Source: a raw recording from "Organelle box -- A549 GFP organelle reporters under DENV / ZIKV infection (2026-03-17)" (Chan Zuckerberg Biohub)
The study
Live human A549 lung adenocarcinoma cells, each well carrying one GFP-tagged organelle marker, were imaged in 3D every 6 h on a spinning-disk confocal under four conditions: two uninfected replicate wells, Dengue virus and Zika virus. Filming began a few hours after virus was added to the infected wells; no dose is given.

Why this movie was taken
It is an uninfected control (well A3), one of 18 uninfected fields with this marker, for comparison with Dengue (9 fields) and Zika (8). It was not chosen for what it shows and may be uneventful. Left panel: GFP-tagged ACTB, a marker for the actin cytoskeleton, as a maximum projection that may not span the cells' whole depth (gamma 0.7; the brightest parts can saturate). Right panel: the same field in label-free phase, one plane. Scale 0.353 µm per pixel. Only 3 frames, at 0, 6 and 12 h after the first; later frames had no cells in focus and were cut. Cells can move, divide or detach unseen between frames. Contrast is fixed; bleaching, drift and focus are not corrected. No channel reports infection.

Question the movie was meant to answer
Without virus, what do cell shape, cell coverage and the ACTB-GFP signal look like over 12 h, and does anything change?

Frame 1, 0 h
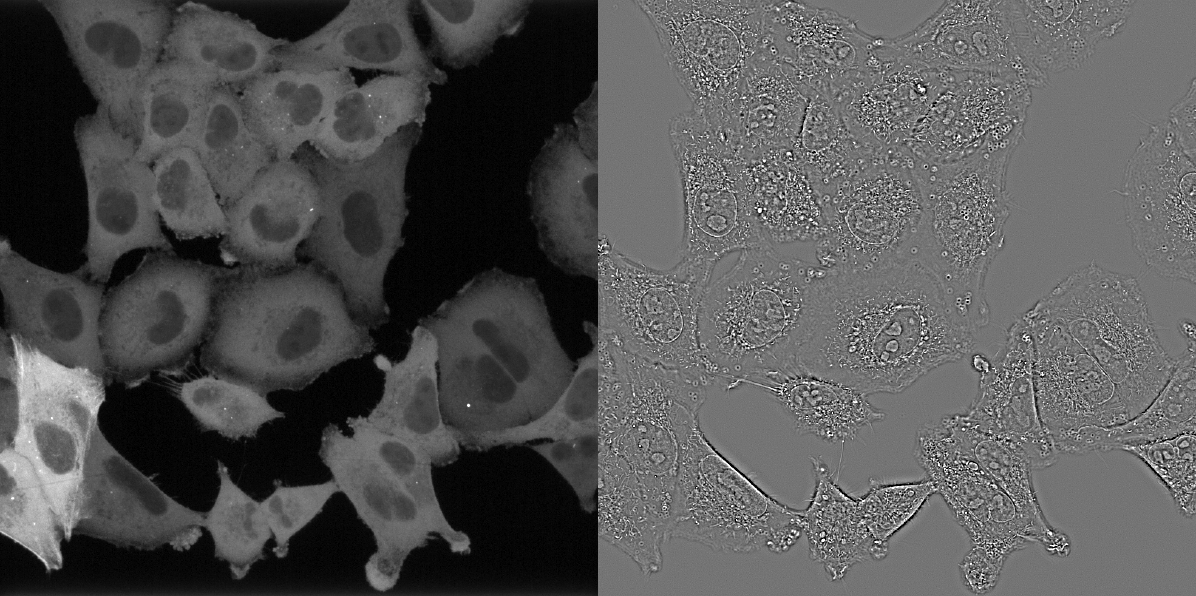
These A549 cells, lung-derived epithelial cancer cells, take their shape from actin, which cycles between soluble monomers and filaments. Filaments polymerising at the margin push out lamellipodia and filopodia, while myosin-bound bundles pull on adhesions to the substrate and to neighbours. ACTB-GFP reports both pools, so a diffuse glow need not mean filaments. As an uninfected control, the field shows how much shape, coverage and signal vary without virus, the baseline for judging Dengue and Zika.

The cells now look viable and adherent: they form a loose, subconfluent island with wide bare gaps, and phase shows flat, granular cytoplasm and intact nuclei with nucleoli. No cell is clearly rounded for mitosis or fragmenting. In most cells ACTB-GFP is diffuse in the cytoplasm and lower in the nucleus, consistent with the active export of actin known from other work. The brightest cells, at the island's edge, also show straight bundles resembling stress fibres, probably because they express more tagged actin or are more contractile. A small cell in the gap holds thin fibres toward its larger neighbours, either filopodia or retraction fibres; one frame cannot tell which. Two small adjoining cells below could be recent sisters, but their division was not seen.

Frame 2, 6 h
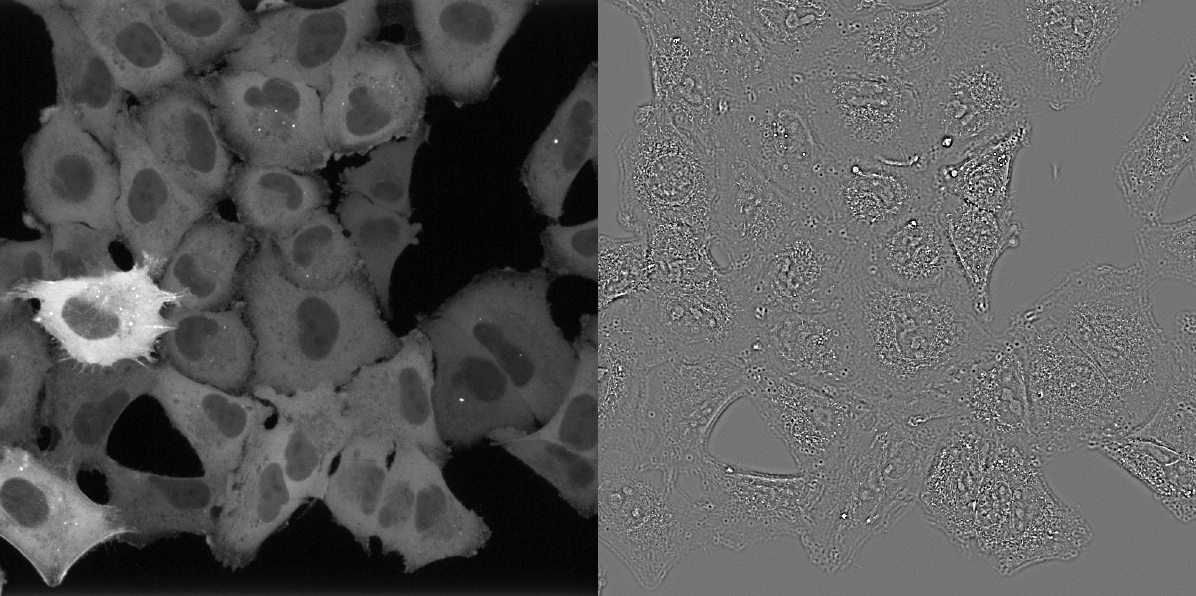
Without virus, the A549 cells have closed much of the central gap, and coverage of the field has risen from about 63% to 75%. Visible nuclei rose too, from roughly 33 to 37, so spreading of the cells beside the gap adds to divisions or arrivals from outside the field. A unit with two touching nuclei now fills the place of the small adjoining pair, and a single cell lies near where the small cell sat; these are probably the same cells flattened, though six hours is too long to track them securely. A rounded-triangular hole of about 600 µm² remains. Its smooth, inward-curving margins suggest edges under tension. Concave edges elsewhere can carry an actin cable (PMC10482382), but ACTB-GFP shows no rim of extra signal here.

Two compact, equally dim neighbours now lie at the island's right edge, where one large dim cell sat. They are probably its daughters, because their nuclei are each about half the size of its nucleus or smaller, although mitosis went unseen.

The brightest cell now bristles with actin-rich spikes over its neighbours, probably filopodia or retraction fibres. It may be one of the earlier bright edge cells, moved and reshaped: its footprint, near 1,100 to 1,200 µm², and its total ACTB-GFP are about the same. Most cells keep diffuse cytoplasmic ACTB-GFP and darker nuclei, so the large changes are in shape and position.

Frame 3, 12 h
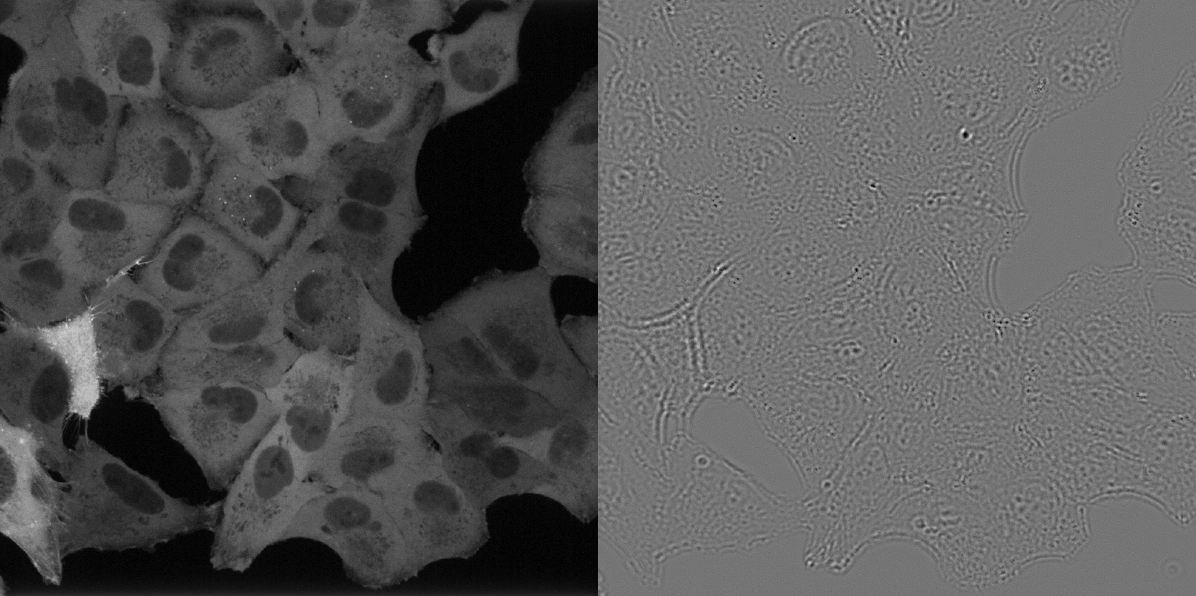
Without virus, the A549 cells form a more continuous sheet, covering about 81% of the field. Visible nuclei have risen to roughly 43, about in step with coverage since the start, so added cells, not just wider spreading, probably fill the space. The free outer margin now bows inward in smooth arcs between anchored points, as expected where contractile tension pulls against adhesions. The compact dim pair at the right edge has flattened into this sheet, its two nuclei still adjacent and the smaller one about twice its former area, which supports recent daughters respreading after division.

The sheet has not sealed everywhere: the internal hole is now longer and larger, about 870 µm², so its borders moved without closing it.

Probably the same brightest cell now shows only as a stippled wedge between neighbours, with a third of its former area and roughly a quarter to a third of its ACTB-GFP, and no visible nucleus. Narrowing alone should not lose so much signal, so much of the cell may lie outside the projected depth, or this may be a fragment or another cell; death or detachment cannot be inferred. Thin actin-rich strands lie where its upper margin stood and across a gap, favouring retraction fibres, the threads migrating cells leave behind (PMC9786993).

Most other cells keep diffuse ACTB-GFP and darker nuclei. Their signal is about 16% dimmer and their perinuclear cytoplasm more finely mottled, probably by organelles excluding actin, but phase focus is lost at this time, so neither change can be read as actin biology.

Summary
Actin lets A549 cells spread, crawl and pull: filaments growing at the margin extend lamellae, and myosin-driven tension works against adhesions to the substrate and neighbours. At 0 h the uninfected cells formed a loose island with wide gaps, with a small cell and an adjoining pair in the central gap. By 6 h these had probably flattened to fill much of that gap, leaving a tension-shaped hole. A compact dim pair, probably recent daughters of the one large dim cell seen there before, lay at the right edge of the main island. By 12 h this pair had probably flattened into a more continuous sheet whose free margins bowed inward between anchored points, yet the hole had enlarged from about 600 to 870 µm², so closure was not one-way. ACTB-GFP stayed diffuse in most cytoplasms and lower in nuclei. The brightest cells carried straight bundles at 0 h; probably one of them was spiky at 6 h, with similar total signal, and showed at 12 h only as a strand-trailing wedge holding roughly a quarter to a third of that signal. No mitosis or death was caught.

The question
Partly. Without virus, cells stay mostly adherent and flat, and coverage rises from about 63% to 75% to 81%. Visible nuclei rise roughly in step (about 33, 37 and 43), so division or arrivals from outside the field probably contribute as much as spreading. Three other uninfected fields, from both wells, filled similarly over 12 h (from 47–57% to 75–78%), so this gain is ordinary here. Individual cells change shape and position strongly. ACTB-GFP keeps its mainly diffuse, nucleus-poor pattern, with large differences between cells. Typical cytoplasmic signal is steady to 6 h and about 16% lower at 12 h, when mottling also looks stronger; the three other fields show no such drop and keep their phase focus, whereas this field loses it, so a change of focal plane is the likelier cause than loss of actin. Six-hour gaps hide divisions and cell identities. These four control fields cannot show any viral effect; a comparison needs the full sets of uninfected and infected fields.

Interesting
1. Many nuclei are kidney-shaped, and at 12 h several have mottled, actin-poor cytoplasm in the concavity. A centrosome and Golgi cluster may be indenting the nucleus; a compact Golgi around the centrosome is typical of G1 (PMC7290758). The shape is clear, the cause a guess. Stain pericentrin, a Golgi marker and lamin A/C, then depolymerise microtubules and see whether nuclei round up.

2. A large dim unit at the right holds two close nuclei at 0 and 6 h, and probably still at 12 h. They could be sister cells that stay paired, or one binucleate cell after failed cytokinesis. A line in phase runs between them, and ACTB-GFP shows a matching seam that reaches a notch in the outer margin at 6 h and runs across much of the unit at 12 h, so two cells are much more likely. A membrane dye, E-cadherin staining and imaging every 10 min would decide.

3. A few cells hold bright ACTB-GFP puncta near the nucleus at all three times. These could be actin-coated endosomes, tagged-protein aggregates or autofluorescent lysosomes; confidence in any one is low. Image untagged cells, and co-label with phalloidin, LAMP1 and an early endosome marker.

